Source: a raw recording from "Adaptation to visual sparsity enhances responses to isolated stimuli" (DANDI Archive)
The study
The authors image genetically targeted motion-vision neurons in the optic lobe of living, head-fixed Drosophila viewing light and dark patterns, and ask whether and how responses depend on stimulus sparsity, that is, whether contrast changes are rare and isolated or dense. The optic lobe is built of repeating columns serving neighbouring points of the visual field.

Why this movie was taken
It is one of many recordings across cell types, not chosen for what it shows. L3 lamina neurons, postsynaptic to photoreceptors, express GCaMP6f (brighter = more calcium) in a 2-7-day-old female. Top: fluorescence. Bottom: change from each pixel's median in this clip (grey none, white brighter, black dimmer). One optical plane; first minute of 15 min; 195 frames, each averaging 4 raw frames, about 0.31 s apart at the stated 13 frames/s (the file also carries a conflicting rate of 3). Background was subtracted and the images smoothed; we corrected no motion or bleaching. Stimulus identity and times, and spatial scale, are not recorded. Speckle is photon noise; paired black and white edges may be tissue motion; faint stripes may be stray stimulus light. The picture may be rotated or mirrored.

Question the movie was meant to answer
Does calcium in L3 neurons change during the visual stimulation experiment, and if so when, where and in which direction?

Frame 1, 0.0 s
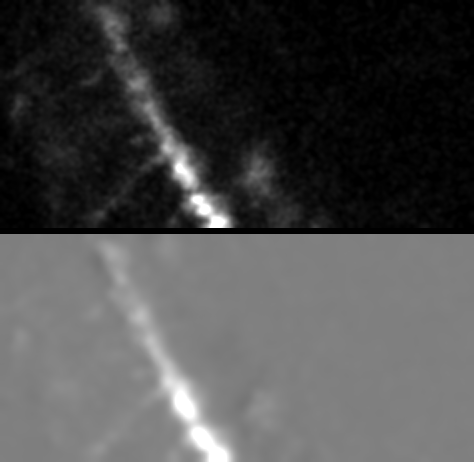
L3 neurons carry luminance and contrast signals from the eye into the motion circuits. In each column, photoreceptors R1-6 release histamine in light, which opens chloride channels and hyperpolarizes L3. Darkening relieves that inhibition, so L3 depolarizes and calcium enters its axon terminal in medulla layer M3, driving transmitter release. L3 was long treated as an OFF-pathway input through Tm9, but it contacts Mi9 most and Mi1 about as often as Tm9, so it serves both ON and OFF circuits (PMC8967382). Earlier work found that L3 responses are comparatively sustained and grow as luminance falls. The experiment asks whether such signals depend on how rare or dense the contrast changes are.

The beaded band crossing the tissue is probably a row of L3 terminals from neighbouring columns, cut side-on in M3. The faint process joining it may be an L3 axon, and the dimmer patches beside it are probably labelled tissue partly out of focus.

The terminals begin with calcium apparently above their typical level for this minute: the whole band exceeds its median, most strongly in the brightest beads, without a matching dark edge that would suggest tissue shift. An elevated, shared state would fit L3 depolarized in darkness before patterns appear, but early bleaching could also make the first frame bright. Because raw differences scale with resting brightness, the brightest beads need not be the most active.

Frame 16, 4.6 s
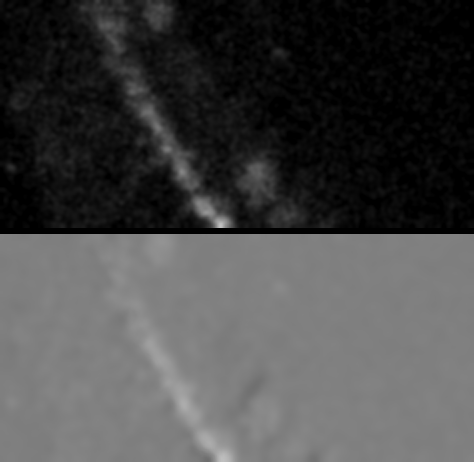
The L3 terminals probably lose calcium here because the screen lights up. Their signal eases over the first three seconds, by about a quarter in the brightest beads, and recovers slightly in the middle of the row by 3.7 s. Then it falls steeply at 4.3 and 4.6 s, to roughly half its starting level. Such a plateau with a slow sag is what a sustained neuron would show in maintained darkness.

The cause of the fall is inferred, since stimulus times are missing. Faint stripes of stray stimulus light are weak for the first four seconds and strengthen at 4.3 s, just as the row starts to drop, and L3 terminals in a second fly fall at the same time of their recording. Light would raise histamine release, hyperpolarize L3 and close voltage-gated calcium channels, leaving pumps to clear the terminals.

The patches beside the row keep most of their brightness, which argues against bleaching. The putative axon fades with the terminals, as one neuron losing calcium would. The tissue also moves a little, so the size of the fall is approximate. The terminals still sit above their median at 4.6 s.

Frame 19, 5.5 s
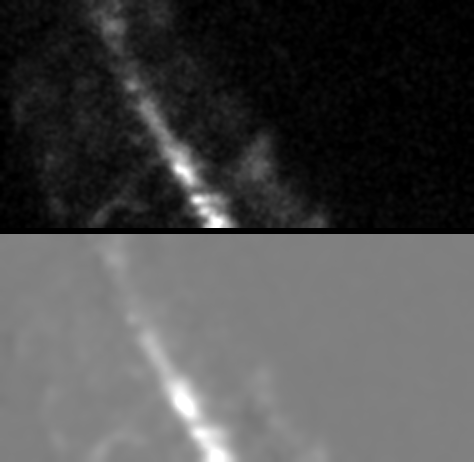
The L3 terminals reach a calcium minimum at 4.9 s and then refill quickly, probably because the light has gone off again. The whole row rises about twofold by 5.2 s, most steeply around the putative axon's junction, and gains a little more by 5.5 s. Stray stimulus light weakens at 5.2 s after about a second of being stronger. Less histamine would let L3 depolarize and reopen calcium channels in all these columns together, and GCaMP6f follows a rise this fast.

The putative axon brightens in the same step, as expected if one depolarization raises calcium along the axon and in its terminal. The tissue does shift at this moment: the larger neighbouring patch moves slightly and gains about a fifth in brightness, and the far-end patch fades. That shift may inflate the rise, but it is much too small a change to account for a doubling in the terminals and a tripling of the beads near the junction.

This makes the earlier fall more likely to be neural too, since calcium dropped and recovered with an apparent flash of light.

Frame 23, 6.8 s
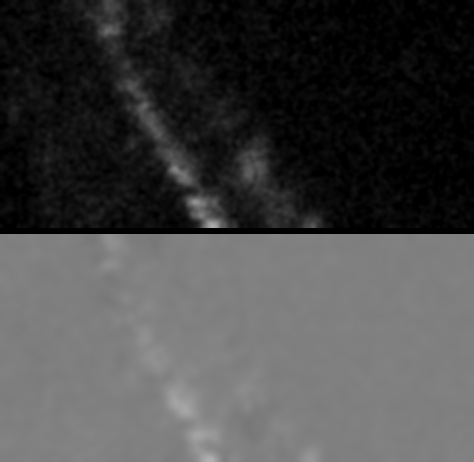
The L3 terminals lose calcium a second time, again probably to a flash of light. The row holds a plateau through 6.2 s, then drops by 6.5 s and further by 6.8 s, to about half. Stray stimulus light strengthens from 6.2 to 6.8 s, so the fall begins within roughly one image of it. Histamine from the illuminated photoreceptors would hyperpolarize L3, close its calcium channels and leave clearance and GCaMP6f's own decay to set the slope.

The gap and paired bead clusters nearest the putative axon remain recognizable as they weaken, and the larger neighbouring patch loses only about a tenth of its brightness, so neither blur nor a general dimming explains the change.

Some movement is present: the axon fades at 5.8 s while the terminals stay bright, returns straighter at 6.2 s, then vanishes as they dim. Its visibility therefore depends on position as well as calcium and does not reliably predict terminal brightness.

The falls near 4.3 and 6.4 s are about two seconds apart, which suggests a regularly flashing screen.

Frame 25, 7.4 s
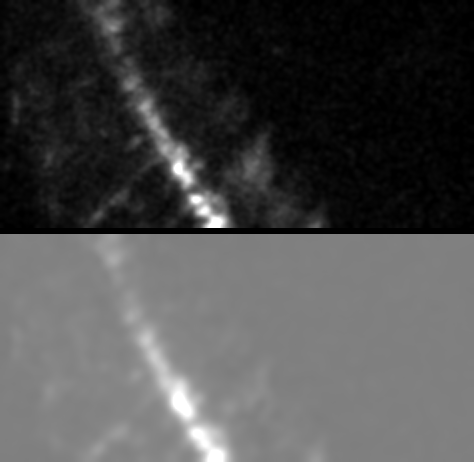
The L3 terminals take up calcium again, rising from about their low level at 7.1 s to their full high state by 7.4 s. The row's signal nearly doubles in that single step, and more than doubles in the beads near and beyond the axon's junction. Darkening would do this: photoreceptors release less histamine, L3 depolarizes in many columns at once and its calcium channels open. Stray stimulus light has faded again by 7.1-7.4 s, which fits.

The putative axon and other fine processes on its side light up in the same step, probably because calcium rises there too. Beads look sharper partly because they now stand out from the background, though some refocusing cannot be excluded.

Tissue position does not explain the change. The larger neighbouring patch lies in much the same place in this high state as in the preceding low one, and its brightness rises by only about a tenth.

This is the second rise in two seconds, so the terminals seem to be following a repeating light-dark cycle.

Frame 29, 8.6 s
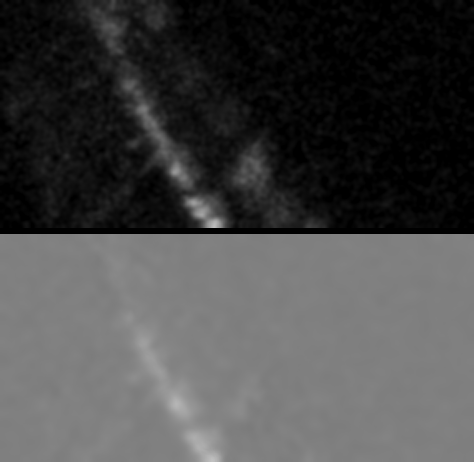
The L3 terminals lose calcium for a third time, most likely because light has returned. The row holds its bright state through 8.0 s, then dims along its length in two steps, at 8.3 and 8.6 s, while the paired bead clusters and the gap between them stay recognizable in place. Stray stimulus light strengthens at 8.3 s, as the fall begins. A decline over about 0.6 s suits histamine hyperpolarizing L3, followed by calcium clearance and GCaMP6f's own decay. The putative axon fades along with the terminals but keeps a faint stub at its junction, as a dimming process would.

The larger neighbouring patch keeps nearly the same brightness, so the loss belongs to the terminals. The patch shifts slightly, and movement may still colour the exact sizes.

The last three falls, near 4.3-4.6, 6.5 and 8.3 s, are about 2 s apart, with rises near 5.2 and 7.4 s. Alternating light and dark, each lasting about a second, explains this best. The first four seconds lacked the rhythm and probably were a steady dark period.

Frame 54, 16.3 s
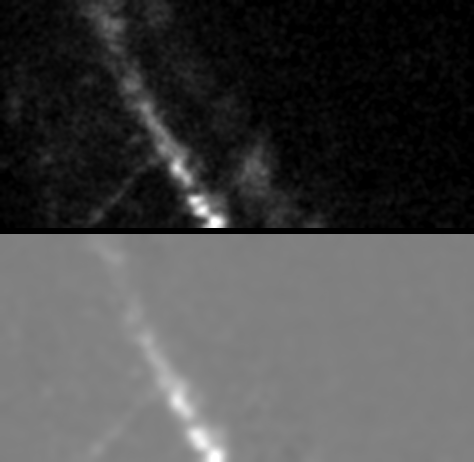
The L3 terminals cycle regularly between high and low calcium, as expected if the screen keeps flashing. The row reaches lows at 8.9, 11.1, 12.9 and 15.1 s and highs near 9.5, 11.7, 13.5 and 15.7 s, a period of 2.0 s, with fast rises and falls spread over about a second. Stray stimulus light strengthens around 8.3, 10.5, 12.5 and 14.5 s, each time as the row starts to fall, and weakens before each rise. Light therefore probably hyperpolarizes L3 through histamine, and the intervening dark second lets calcium back in. L3 in a second fly shows the same cycle.

The putative axon brightens with each high, as expected if one depolarization raises calcium in axon and terminals. The larger neighbouring patch changes little, and its position is similar in high and low states, so movement makes at most a small contribution.

The highs shrink gradually, by about a fifth near the axon's junction, while the patch stays near its level. Adaptation to the repeated flashes could do this; some bleaching or drift of the terminals out of plane could too.

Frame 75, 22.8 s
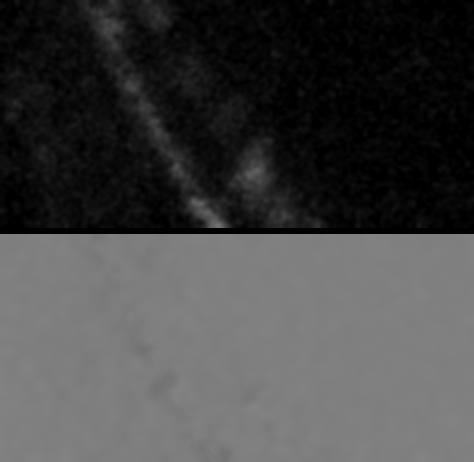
The L3 terminals complete one more flash cycle and then hold a high calcium level for about 4 s. The row dims by 16.9-17.2 s, though it stays above its median, rises along its length by 17.5 s, and remains high through 21.2 s without a dip. It sags by about a fifth over that time, then falls from 21.5 s to its low level by about 22.5 s. At 21.5 s the paired bead clusters and the gap between them are still recognizable, so the terminals themselves lose signal.

The 2 s cycle thus gives way to a long high. Stray stimulus light is weak throughout 17.8-20.9 s and doubles at 21.2 s, one image before the fall, so the screen was probably dark and then lit. Less histamine would keep L3 depolarized and its calcium channels open. The slowly sagging plateau shows the sustained signalling expected of L3.

The putative axon is bright during the high and fades with the terminals; bends in it show some tissue movement. The larger neighbouring patch stays almost steady, arguing against general dimming.

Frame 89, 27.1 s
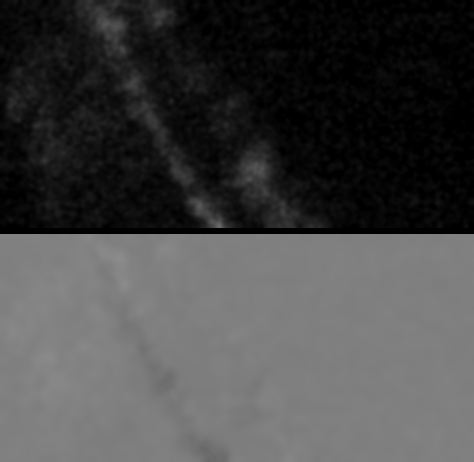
The L3 terminals stay in their low-calcium state for all of this interval, at about a third of the level they held in the first dark seconds. The row sits at or slightly below its median in every image from 22.8 to 26.8 s, with no brief peaks, and the putative axon is out of view. Stray stimulus light stays strong throughout, so the screen is probably lit. Steady histamine would hold L3 hyperpolarized and its calcium channels mostly closed, which is the other half of a sustained luminance signal. The 2 s cycle has ended.

At 27.1 s calcium probably begins to rise in only part of the row. The far end brightens by about a fifth to a third, and diffuse labelled tissue on the putative axon's side becomes clearer, while the middle and near end stay low. The larger patch has not moved or changed brightness, so displacement is a poor explanation. Since each column views its own point, a darkening confined to one part of the visual field could raise calcium in those columns alone.

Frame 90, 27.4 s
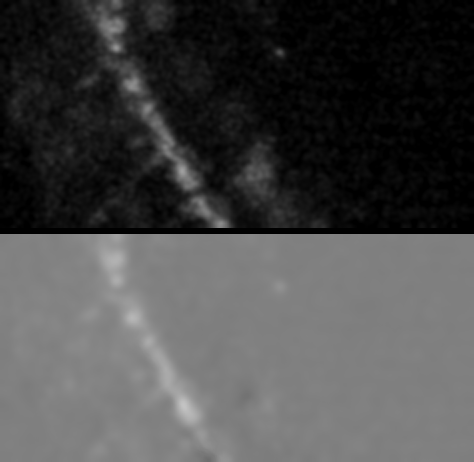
Calcium rises along the row of L3 terminals, led by the far end. In one 0.3 s step the far and middle columns climb to two to two and a half times their low level, while the terminals beside the larger patch reach only about one and a half times theirs and keep a dark edge against their median. The far end had already begun to rise at 27.1 s, so the activation seems to run from there toward the near end.

Neighbouring columns view neighbouring points, so a dark bar or edge crossing a lit screen would cut histamine release column by column, letting each L3 depolarize and admit calcium in turn. Stray stimulus light stays present, as expected if most of the screen is still bright.

The putative axon and an isolated spot beyond the row brighten too, probably because these labelled processes also carry calcium. The larger patch neither moves nor changes much in brightness, so a return from a displaced plane does not explain an ordered rise. The beads look sharper mainly because they are brighter.

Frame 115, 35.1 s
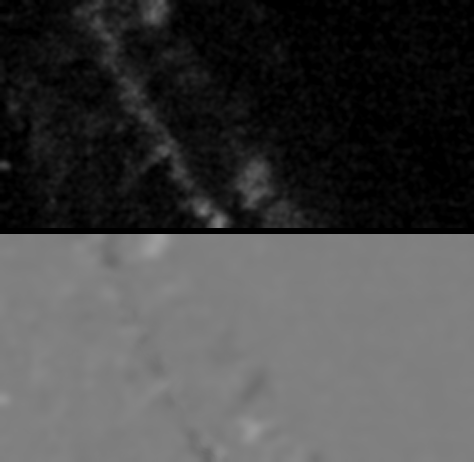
The L3 activation finishes crossing the row, and calcium then stays low. At 27.7 s the terminals beside the larger patch and near the axon's junction peak at three to four and a half times their low level, while the far end is already falling. The row is nearly back to its median by 28.6 s, the near end last. A passing dark bar or edge would produce such a brief response, with light and histamine returning behind it.

From 28.6 s every image shows the low state, with no peaks. Stray stimulus light remains strong, so L3 is probably held hyperpolarized by steady illumination.

The brain moves in this stretch: pale and dark edges flank the row from 30 to 34 s, and by 35.1 s the larger patch is displaced, the far-end patch brighter, and a short piece of the putative axon in view. The beads are distinct, yet the row stays dim. Movement alone therefore does not reproduce the bright states, which strengthens the case that those are calcium rises.

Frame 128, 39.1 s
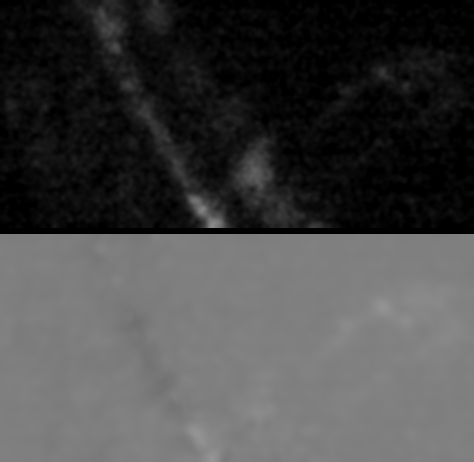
The L3 terminals remain in their low-calcium state through 38.8 s, so it has now lasted about 10 s without a peak. The row sits at or slightly below its median even as the displaced larger patch returns to its usual position by about 36 s, so tissue position changes without changing the terminals. The putative axon fades from view by 36.3 s. Stray stimulus light stays strong, and steady histamine-driven hyperpolarization would hold calcium channels mostly closed.

At 39.1 s calcium rises in the terminals beside the larger patch, by about 70 percent, while the middle and far end stay low. The patch has not moved, so this is probably a local response: because each column views a different point, a dark feature entering one part of the visual field would depolarize only these L3 cells.

A faint arching structure, first visible at 38.8 s well beyond the larger patch, brightens with them. It is probably another labelled process whose own calcium rises early, though its identity is unknown.

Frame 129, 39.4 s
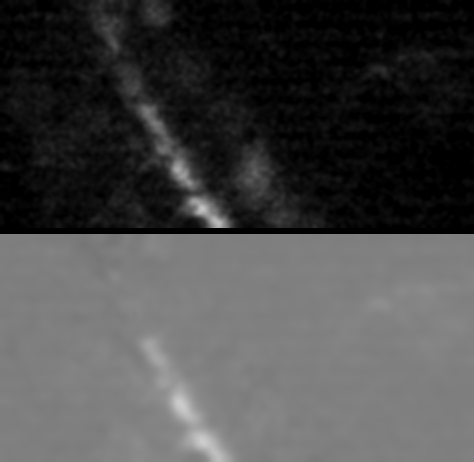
Calcium rises through the row of L3 terminals from the near end. The terminals beside the larger patch, which brightened at 39.1 s, now reach nearly three times their low level; those near the axon's junction rise three- to fourfold, the middle about twofold, and the far end has not yet responded. This ordered front runs opposite to the one at 27.4 s, where the far end led.

A dark bar or edge crossing the lit screen in the reverse direction would do exactly this, relieving histamine inhibition in one column after the next so that each L3 depolarizes and opens its calcium channels. Tilting tissue is a weaker explanation, because the larger patch stays in place and loses only about a twentieth of its brightness.

A faint axon stub returns at its junction as the beads there brighten, as expected if calcium rises in the neuron's axon too. The arching structure is already weakening, so it led the near terminals. Stray stimulus light persists, so the screen as a whole is probably still bright.

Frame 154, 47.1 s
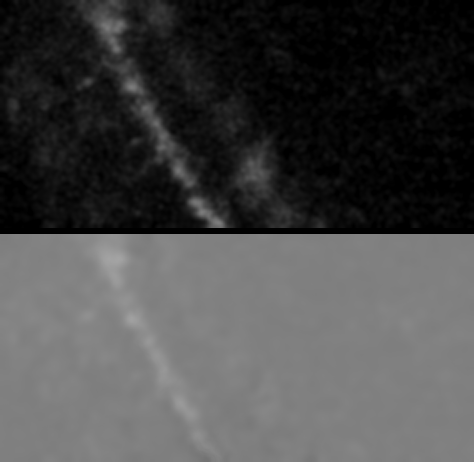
The L3 activation completes its passage, and a second one follows the same route. The far end brightens to about twice its low level at 39.7-40.0 s while the near end is already falling. The row is close to its low level by about 41 s and stays there through 45.8 s, with the gap between bead clusters still recognizable, so blur does not explain the low. Stray stimulus light remains, consistent with L3 held hyperpolarized by histamine.

At 46.2 s the near end starts to rise. By 46.5 s it and the terminals near the axon's junction are at two to four times their low level, by 46.8 s the middle peaks, and by 47.1 s the far end peaks while the near end has nearly recovered. The image at 47.1 s thus catches the tail of a travelling response, not a weak shared one. Both fronts cross the row in roughly half a second in the same direction, as a dark bar or edge passing neighbouring columns would make them. The larger patch hardly moves or changes, so tilt is unlikely.

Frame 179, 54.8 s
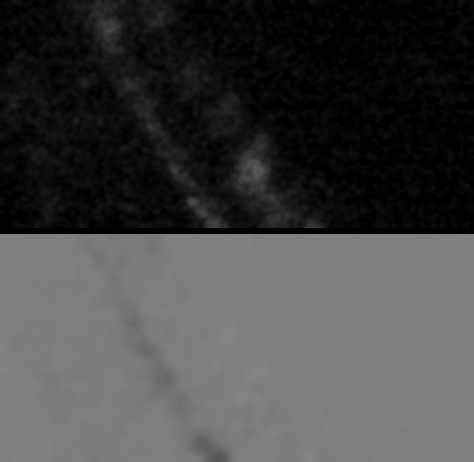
The last L3 columns recover, and calcium then stays low in the whole row. The near end is already at its low level by 47.7 s, and the far end follows by 48.3 s, so the fall travels in the same order as the rise. Light returning behind a dark bar or edge would do this, with histamine hyperpolarizing each L3 in turn.

From 48.3 to 54.8 s every image shows the row slightly below its median, with no brief peaks. Stray stimulus light remains strong, so steady illumination probably keeps few calcium channels open. The bead clusters and the gap between them remain recognizable at 52.3 and 54.8 s, so blur alone does not explain the dimness. The small spots on the axon's side vanish along with the high, as calcium signals in fine processes would.

The row is about a fifth dimmer than in the lit period near 25 s, most in the terminals beside the larger patch, while that patch is steady. This argues against general bleaching; calcium declining slowly in steady light, bleaching confined to the terminals or slow drift could explain it.

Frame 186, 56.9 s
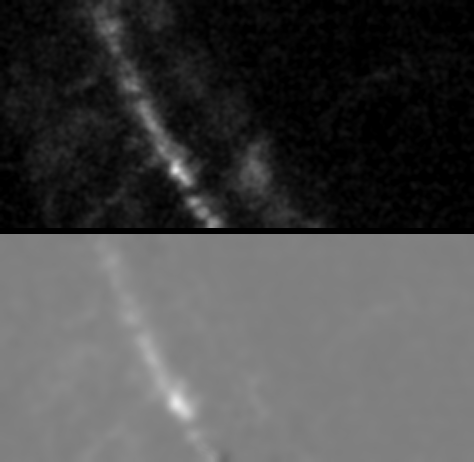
Calcium begins to travel along the row of L3 terminals again, this time from the far end. The row stays below its median through 56.3 s. At 56.6 s the far end jumps to between two and three times its low level, together with diffuse labelled tissue on the axon's side, while the terminals beside the larger patch do not respond. By 56.9 s the middle and the beads near the axon's junction peak at four to five times their low level, the far end is already falling, and the near end has started to rise.

Neighbouring columns view neighbouring points, so a dark bar or edge crossing a lit screen would relieve histamine inhibition in sequence, letting L3 depolarize and admit calcium. The order is that of 27.4 s and the reverse of 39.4 and 46.5 s. Tilting tissue is unlikely to produce both orders, and the larger patch stays in place and brightens slightly.

The putative axon returns with the beads at its junction, and the arching structure reappears faintly, probably as a labelled process that also responds.

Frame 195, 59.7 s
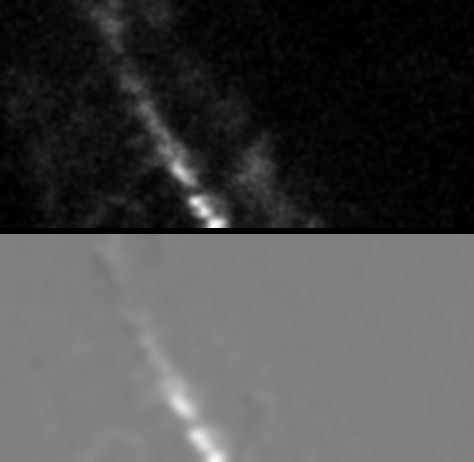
The L3 activation reaches the terminals beside the larger patch, and then a second, lasting rise follows. These terminals brighten to nearly five times their low level at 57.2 s, so the front crossed the row from the far end in about 0.6 s. Calcium dips by about a quarter at 57.5 s, climbs again to a peak at 58.2 s, and sags by under a fifth by 59.7 s. The first peak fits a dark bar or edge passing the columns in turn.

The second fits the screen going dark. Stray stimulus light fades at 57.8-58.2 s, just as the row climbs, and stays weak to the end. Less histamine would leave L3 depolarized and its calcium channels open, and a sagging plateau is the sustained response expected of L3.

The far end responds very little to this lasting darkness, although it more than doubled as the front passed. Its columns may view a part of the field that changes less, or respond more transiently. The larger patch stays in place and about as bright, so tilt does not explain the plateau.

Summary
L3 neurons relay luminance and contrast from photoreceptors to the medulla. Light releases histamine, which hyperpolarizes L3; darkening lets it depolarize and admit calcium into its terminals, which feed both ON and OFF circuits (PMC8967382). The beaded row is probably L3 terminals of neighbouring columns in M3.

The terminals followed a clear program. They were high from 0 to about 4 s, then cycled seven times between low and high with a 2.0 s period (lows at 4.9, 6.8, 8.9, 11.1, 12.9, 15.1 and 16.9 s). They stayed high from 17.5 to 21.2 s, then fell and remained low, apart from four brief responses that travelled along the row near 27.4, 39.5, 46.6 and 56.9 s. A lasting high began at 58.2 s.

Faint stray stimulus light was weak during the long highs, strengthened before each fall, and stayed strong during the long lows. So the screen was probably dark, flashing, dark, then lit with dark features crossing it, then dark again. Tissue moved a little, but position did not predict brightness.

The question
Yes. L3 terminal calcium changes in both directions: up with apparent darkness, down with apparent light. In steady light the row sits at about a third of its early dark level. The change lies in the terminal row and putative axon, strongest near and beyond the axon's junction, while the larger neighbouring patch changes little. Four travelling responses run far to near end (27.4, 56.9 s) or near to far (39.5, 46.6 s), each in roughly half a second. Movement is not the main cause: tissue shifts at 30-36 s brought no rise, the patch is still during the travelling responses, and L3 in a second fly shows the same sequence with the same order, a few events up to about a second later. The light state is inferred from stray light, not recorded, so responses cannot be assigned to particular stimuli or to sparsity.

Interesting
1. Far-end terminals more than double as a dark feature passes, yet rise little in the lasting dark from 58.2 s, when near-end terminals reach over five times their low level. These columns may view a less changing part of the field, or respond more transiently. Confidence: high for the pattern, low for its cause. Test: map each column's receptive field, then give full-field dark steps.

2. L3 responses decline within the minute: flash highs near the axon's junction shrink by about a third from the first dark plateau to 16 s, and the lit level is about a fifth lower after 48 s, while the patch changes much less. Yet the near end recovers to over four fifths of its starting level at 58.2 s. Adaptation, or bleaching of the terminals, could contribute. Confidence: moderate for the trend, low for adaptation. Test: repeat identical flashes after rests, with a red reference fluorophore.

3. The travelling responses reverse direction, as a neural map of moving dark features should. Confidence: high for the order, moderate for the cause, since the stimulus is not recorded. Test: vary edge speed; the delay along the row should scale inversely.

